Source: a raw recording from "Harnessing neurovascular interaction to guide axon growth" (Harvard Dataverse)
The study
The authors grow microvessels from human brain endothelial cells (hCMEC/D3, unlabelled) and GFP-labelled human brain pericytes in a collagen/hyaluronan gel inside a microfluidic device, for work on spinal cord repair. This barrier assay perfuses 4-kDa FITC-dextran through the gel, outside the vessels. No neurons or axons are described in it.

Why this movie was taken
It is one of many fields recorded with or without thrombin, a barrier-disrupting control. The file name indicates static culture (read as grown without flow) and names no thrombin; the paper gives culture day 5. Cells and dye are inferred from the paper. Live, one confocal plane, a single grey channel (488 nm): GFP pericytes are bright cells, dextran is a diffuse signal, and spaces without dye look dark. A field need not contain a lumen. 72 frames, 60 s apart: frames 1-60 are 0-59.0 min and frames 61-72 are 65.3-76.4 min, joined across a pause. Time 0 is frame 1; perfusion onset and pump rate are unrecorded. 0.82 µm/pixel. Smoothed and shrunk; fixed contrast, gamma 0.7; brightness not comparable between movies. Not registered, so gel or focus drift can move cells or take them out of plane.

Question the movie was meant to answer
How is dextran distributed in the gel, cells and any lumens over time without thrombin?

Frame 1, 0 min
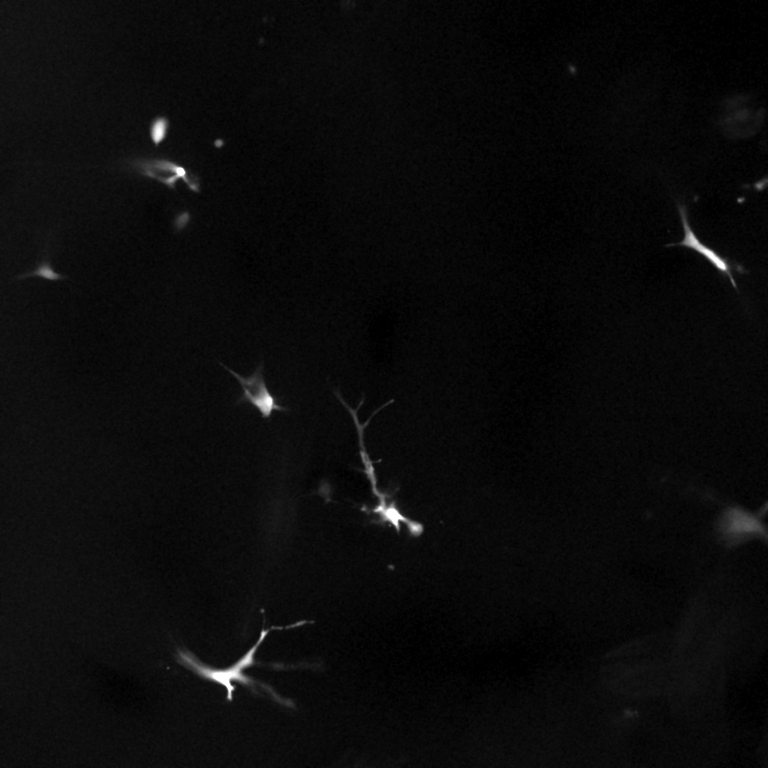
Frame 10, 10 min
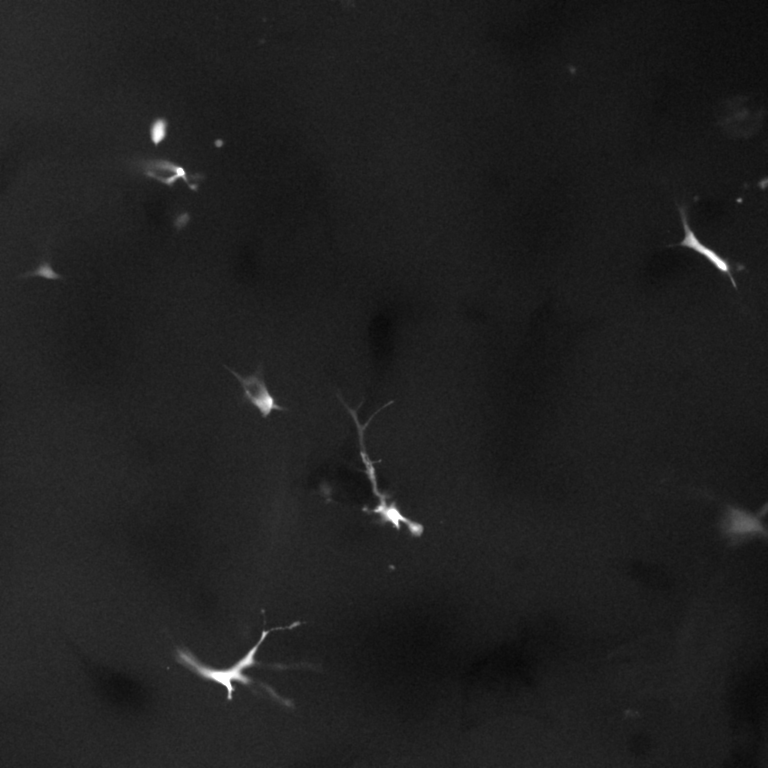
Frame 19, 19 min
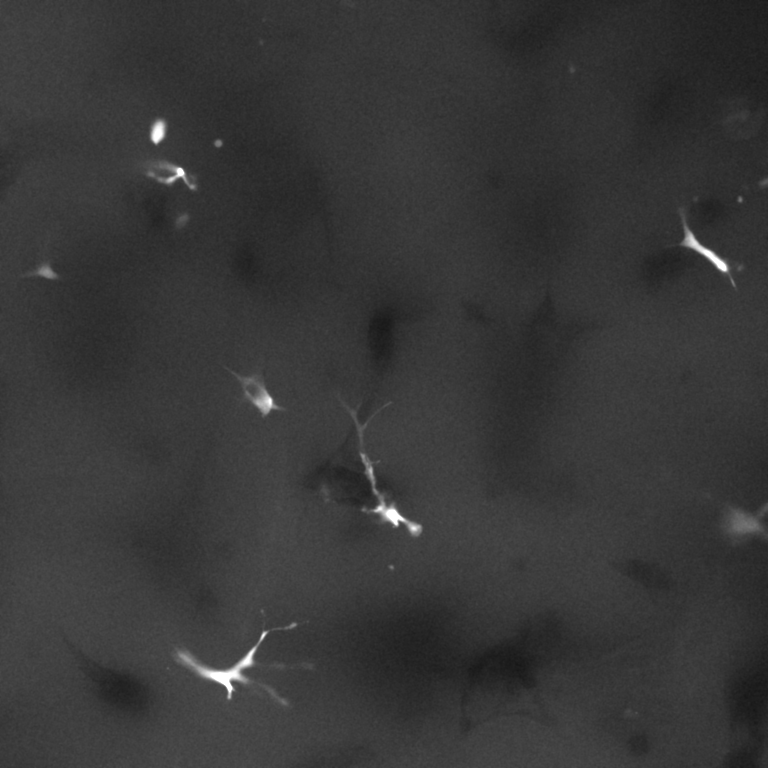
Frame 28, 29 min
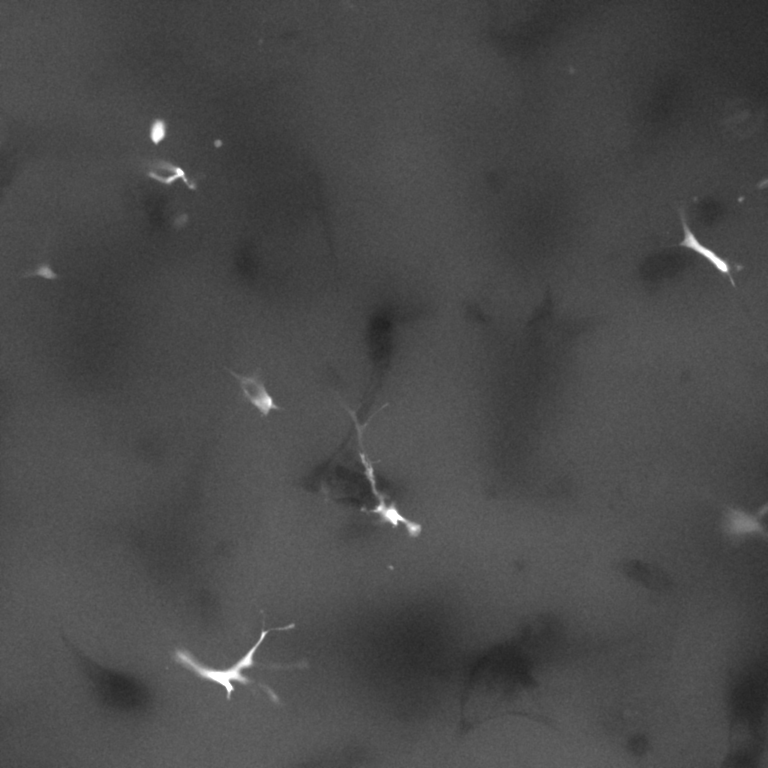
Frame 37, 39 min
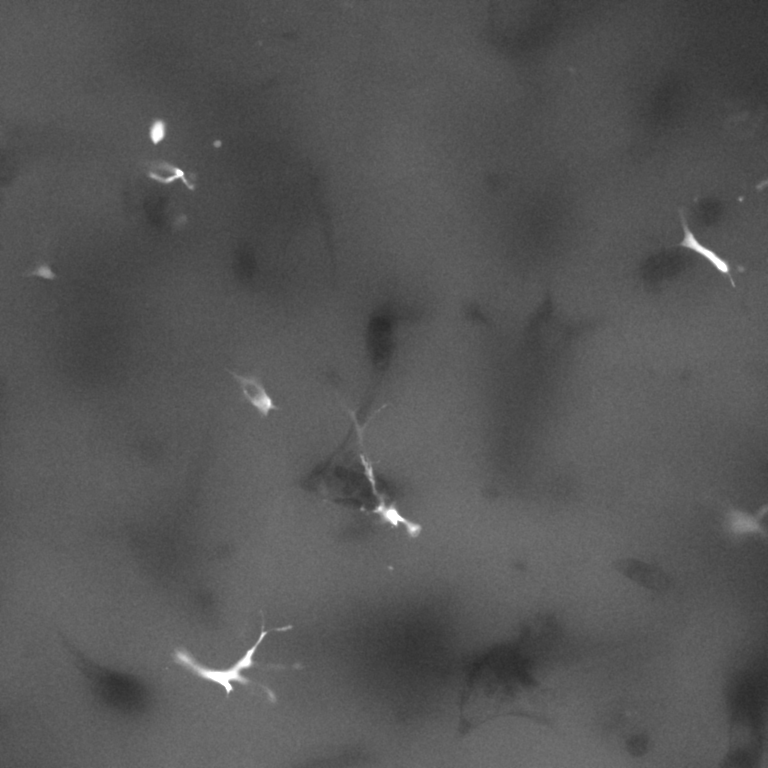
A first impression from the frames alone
One pericyte withdraws its fine branches one after another while its thick arms hold. In the frames the thin branches shorten at different times, and tips that move become blunt and bright as they travel inward. The spiky, branched cell ends as a smooth crescent on the same thick arms. A moving bright tip indicates cytoplasm being drawn back, which focus loss or bleaching would not produce. The order suggests that each branch has its own adhesion or cytoskeletal threshold, rather than the whole cell relaxing or detaching. The cause is unknown: dye perfusion, 488 nm light, a temperature or medium change, or normal probing are all possible.

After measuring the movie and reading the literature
A brain pericyte pulls in three thin branches
In this 76-minute movie one green-labelled support cell of brain blood vessels appears to draw in three thin arms on different but overlapping schedules while its main arms stay in place; a slow change of focus cannot be fully excluded, and what set it off is unknown.

The deciding test, a z-stack, does not exist for this movie, and no perfusion, dye or light control is available. Within that limit, the lowest pericyte does appear to withdraw fine branches: 3 of its 6 measured projections have an end that travels inward. The upper goes from about 42 to 15 um, the lower from about 47 to 31 um, and the faint middle one, about 45-50 um long, is drawn in until it joins the body. A short spur also shortens.

Timing differs by branch. The upper shortens from the start, with a step near frame 50; the lower moves mainly in frames 21-29 and the middle mainly in frames 42-51. These phases overlap, so 'staggered' fits better than 'one after another'. The upper and lower estimates depend partly on the threshold, though the kymographs agree. Beaded stubs remain at the end. The vertical spike stays in place and is lost against rising dextran, and the thick left arm does not shorten.

Several measurements count against the reading. After removing the dye offset, the lower and middle tips brighten, but the upper does not lastingly. Excess-signal sums are uncorrected for noise, and the left arm brightens more than the retracting branches, so they cannot show cytoplasm being gathered. Focus probably changes slowly. In another movie a filopodium that seemed to shorten was back at full length after a focus jump. There is no projection or averaging over depth here, but a single plane crossing tilted branches could imitate some of this. Display smoothing and gamma could not move a tip by 16-45 um; the pause hides part of the middle branch's final approach. Branch-specific pauses and the sharp upper branch still favour real retraction, at about 0.8.

The mechanism is untested. Different timings do not show separate adhesion or cytoskeletal thresholds. Among neighbours, 3 of 5 measured projections shorten by threshold and 2 do not; most losses look like fading in place. None of 5 other movies shows a clear repeat, 4 of them examined closely.

The source paper's passages that I read concern dextran and permeability. The nearest paper opened shows human brain pericytes in 2D extending and contracting processes, and withdrawing them under noradrenaline, though area was stable over 20 min in live culture. Fibroblasts do the same in collagen, and dendritic cells retract single protrusions after local microtubule loss. What remains new is one cell's branch timing in a 3D gel, of modest value.

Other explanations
(1) Slow focus drift sliding one optical section along oblique branches: about 0.15 as main cause, likely as a contributor. Against: one common drift would not readily give branch-specific pauses and fast phases, and the upper branch looks sharp throughout. Branches of different tilt weaken this argument. A z-stack would decide.
(2) Rising dextran hiding dim GFP: explains the vertical spike and the fading of the central cell's Y-shaped process, and perhaps loss of the faint outer upper tip; does not move a brightening tip. About 0.03.
(3) Bleaching: would dim, not displace, the swellings; about 0.01.
(4) Gel shift or shrinkage: landmark shifts reach about 4.1 px (3.3 um, right-hand cell) and about 2.4 px at this cell, against end shifts of 16-45 um; about 0.01.
If real, spontaneous protrusion-retraction, perfusion or medium change, cooling or handling, and 488-nm light cannot be separated: no dye-free, unperfused or low-light control is available.

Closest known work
Nearest: PMC10693527 (opened at passages). Human brain vascular pericytes in 2D: 'standard' cells are the most active, with extension and contraction of processes; noradrenaline causes process retraction and area loss in 20 min. It also reports no change in cell area, perimeter or circularity over 20 min in live cultures, so whole-cell loss is not routine there. What is left as new: branch-by-branch timing in a 3D collagen/hyaluronan gel, in one cell.
PMC2764386 (opened at passages): fibroblasts in 3D collagen extend and retract protrusions on the spot. Differs: fibroblasts, hours, whole-cell index.
PMC7265309 (opened at passages): dendritic cells retract single protrusions after local microtubule loss, through RhoA-driven contraction. Differs: migrating leukocytes.
Not opened (abstracts or openings only): PMC11378911 (Rho in endothelial retractions), PMC6057109 (adult brain pericyte processes in vivo), PMC8718804 (blue light and motility).

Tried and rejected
First kymographs were misplaced by the 20-px label strip and redone. Fixed thresholds failed on the faint middle branch early and the lower branch late. Conservation of GFP from a check, used in my first version, is withdrawn: sums are not noise-corrected and the non-retracting left arm rises 2.4-fold. Upper-tip brightening is also withdrawn as a lasting change. Sharpness of specks falls for most objects and rises for some, mixing dye, bleaching and focus. n3_field06 branches rejected as a repeat: the far bead fades near 25-26 um without travelling. Neighbours, not drift-corrected: of 5 projections measured in the main movie, 3 shorten by threshold (right cell 15.4 -> 3.7 and 18.2 -> 0.4 um, mid cell 9.6 -> 3.7 um) and 2 end nearly unchanged (16.4 -> 15.6; 16.6 -> 16.4 um). Nine searches found no report of staggered pericyte branch retraction in a gel.

